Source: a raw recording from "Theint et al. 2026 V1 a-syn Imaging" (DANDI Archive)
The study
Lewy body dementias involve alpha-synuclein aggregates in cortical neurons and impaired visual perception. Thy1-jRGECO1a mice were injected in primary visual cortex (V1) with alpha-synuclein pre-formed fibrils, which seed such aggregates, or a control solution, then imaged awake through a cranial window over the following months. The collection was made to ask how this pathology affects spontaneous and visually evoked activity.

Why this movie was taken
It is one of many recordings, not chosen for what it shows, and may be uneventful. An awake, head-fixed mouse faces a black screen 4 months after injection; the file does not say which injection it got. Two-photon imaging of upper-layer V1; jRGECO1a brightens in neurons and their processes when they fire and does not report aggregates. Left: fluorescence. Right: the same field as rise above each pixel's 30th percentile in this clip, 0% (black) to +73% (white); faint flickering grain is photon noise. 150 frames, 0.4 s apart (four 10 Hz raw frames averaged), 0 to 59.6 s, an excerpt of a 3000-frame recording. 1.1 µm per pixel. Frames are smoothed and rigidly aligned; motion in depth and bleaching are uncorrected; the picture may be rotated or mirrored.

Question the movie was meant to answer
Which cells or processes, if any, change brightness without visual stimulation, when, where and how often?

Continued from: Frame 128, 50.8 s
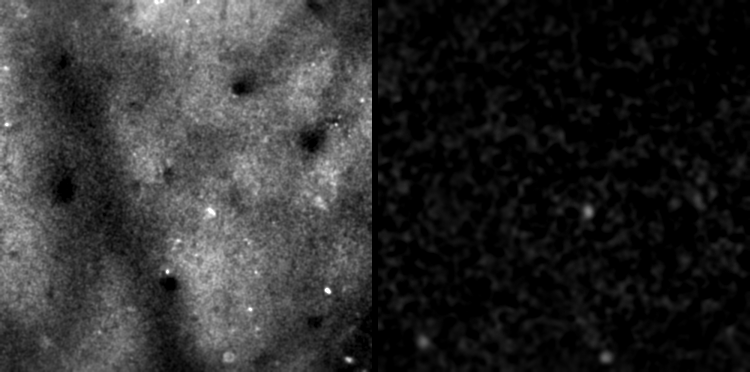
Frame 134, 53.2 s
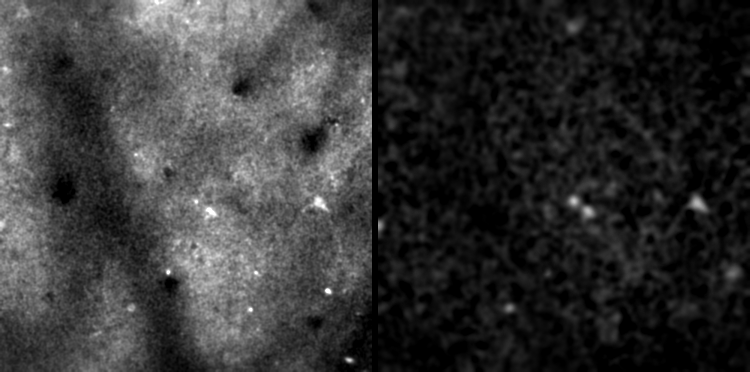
The formerly sustained neuron probably fires again at 53.2 s, amid a shift in tissue depth. Its tapering soma with short arms, at baseline at 52.8 s, stands out with a faint fine process leading away, at the same place as the body that stayed bright earlier in the clip. Calcium entering a soma and its proximal dendrites fits. Neuropil lifts by about 5% and several weaker spots, including the star-shaped element's centre and a spot near the lower part of the vessel shadow, appear in the same frame. The resting texture is also unusual then, so refocusing probably contributes and this is not clear co-firing.

Earlier, a profile cut by the field border beyond the vessel shadow is very bright at 51.6–52.0 s and much dimmer by 52.4 s. A burst whose calcium then clears would produce this, though movement at the border cannot be excluded.

The ring-shaped soma's rise ends by 51.2 s. It returns weakly only at 52.0 s; a small burst or a slight focus change could do this. The mid-field punctum and a close neighbour brighten together by 53.2 s, supporting separate structures rather than one travelling signal.

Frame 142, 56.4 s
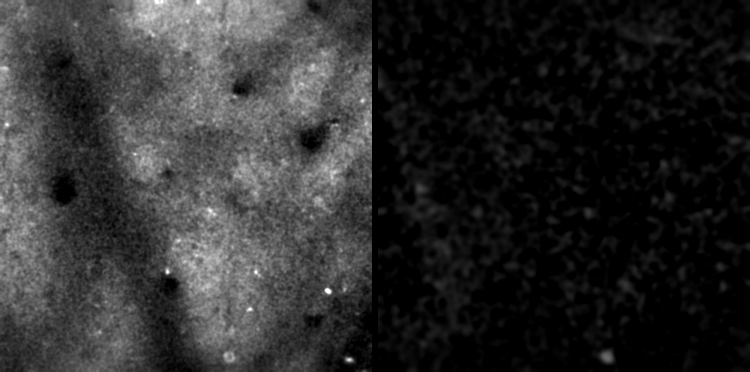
Firing passes from the formerly sustained neuron to the ring-shaped soma near the tissue edge, the same one that fired at 48.4–50.4 s. The first stays bright at 53.6 s, in a rounder outline, although most of the neuropil lift around it has gone. This strengthens the case for a real calcium rise rather than refocusing alone. By 54.0 s it is near baseline; calcium clearance fits such a drop, and a depth shift may add to it. A short oblique profile near the field border, bright at 53.6 s, is also fading then.

The ring-shaped soma is weakly raised at 54.8 s, then brightens sharply at 55.2 s and is strongest at 55.6 s while diffuse neuropil falls, favouring a spike train. Its rise halves by 56.0 s and shrinks further at 56.4 s while its rim remains distinct, which fits calcium clearance after spiking slows or stops.

One of the paired mid-field puncta persists through 55.2 s and then fades, but its earlier focus dependence leaves this ambiguous. By 56.4 s the neuropil is back near its baseline, and the fading soma is the only clear signal.

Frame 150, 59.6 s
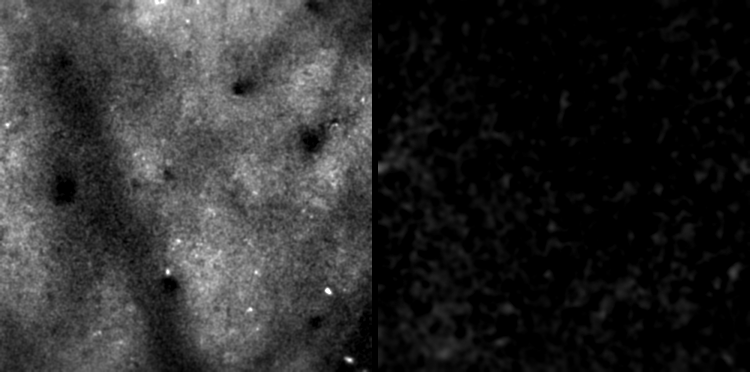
The oblique process that was active as the clip opened, probably a dendrite, fires again before the local network goes quiet. It lights up by 56.8 s, peaks at 57.2 s, weakens at 57.6 s and is lost by 58.0 s. Most neuropil is near or below baseline at onset, and no other structure rises as strongly, so calcium entry during a short burst followed by clearance fits. A small profile just beyond one end at 56.8 s is the formerly sustained neuron's body. The process is probably not simply that cell's dendrite: it stayed nearly silent during the neuron's long episode, and at 57.2 s it peaks while the body is at baseline.

The ring-shaped soma fades by 56.8 s and is lost at 57.6 s. It shows one more weak rise at 58.4 s, then goes; a small burst or a slight focus change could explain it.

By 59.6 s no element clearly fires. Across the clip, spontaneous activity is sparse and mostly asynchronous, carried largely by a few cells that fire repeatedly. One neuron is sustained for several seconds and returns later, and the ring-shaped soma fires in about six clear bouts. Depth shifts make some counts unreliable, and nothing here identifies the injection.

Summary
This patch of upper-layer V1 works by sparse, mostly asynchronous firing: calcium enters single neurons as they spike, brightens jRGECO1a, and is quickly cleared. A few cells carry most of it and fire repeatedly. A ring-shaped soma near the tissue edge fires at 0–1.2, 18.0–19.6, 37.2–38.0, 42.0, 48.4–50.4 and 55.2–56.0 s. A neuron with tapering dendrites flickers from 4.4 s, stays near the display ceiling from 6.0 s to about 13.6 s with brief dips, and returns for short rises, as at 20.8–22.0, 28.8, 33.6 and 53.2 s. A long, thin process shows with it at 9.2 s, and neighbours fire briefly, most clearly together at 9.6 s. An oblique process is active at 0 and 56.8–57.6 s, and a star-shaped neuron at 42.8 s. Quiet stretches separate these, as at 23.2, 28.0 and 59.6 s. Neuropil rises and falls diffusely by up to about 10%. Tissue movement probably contributes around 4.8–7 s, but texture is unchanged at 8.4, 35.6 and 42.8 s, so the cause there is open.

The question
Partly answered. Individual somata and some processes brighten without a visual stimulus, at scattered sites. Most bursts last from one frame to about 2 s; one neuron stays active for over 7 s. How often varies by cell: the ring-shaped soma has about six clear bouts in one minute, plus weaker rises, while several elements fire once or twice. The ring-shaped soma is the strongest evidence, because its bursts follow neither neuropil nor focus, as at 42.0 s. The clearest co-activation is at 9.6 s. No network-wide volley is proven; one-frame lifts at 8.4 and 42.8 s are candidates. Depth shifts still hide and reveal some structures, chiefly the mid-field puncta, so counts for the tapering neuron after 16 s are uncertain. The injection is unknown, so pathology cannot be judged.

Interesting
1. One neuron fires far longer than its neighbours (6.0–13.6 s). It could be unusually excitable, receive strong transient input, or clear calcium slowly, though its later rises end within a frame or two. The episode begins as the tissue shifts, so focus may add to it. I am confident of the prolonged signal, but not its cause. The full recording, targeted electrophysiology and post-hoc aggregate staining of that cell, compared with control-injected mice, could separate these.

2. Several nearby neurons are active around that cell, with a third joining abruptly at 9.6 s. The third neuron and a forked element brighten together again at 36.4 s. They may share input or connect recurrently. Confidence is low, because overlaps can be chance or refocusing. Correlations across all 3000 frames against time-shuffled data, with pupil or running records, would test it; holographic stimulation could test connection.

3. Some bright puncta persist from 0 to 59.6 s without clear firing. They may be indicator trapped in lysosomes, reported for jRGECO1a (PMC4846379, PMC6181368), or lipofuscin, which would suggest cellular ageing or degradative load. Persistence is clear, identity a guess. Emission spectra, uninjected and indicator-free mice, and LAMP1 staining would help.

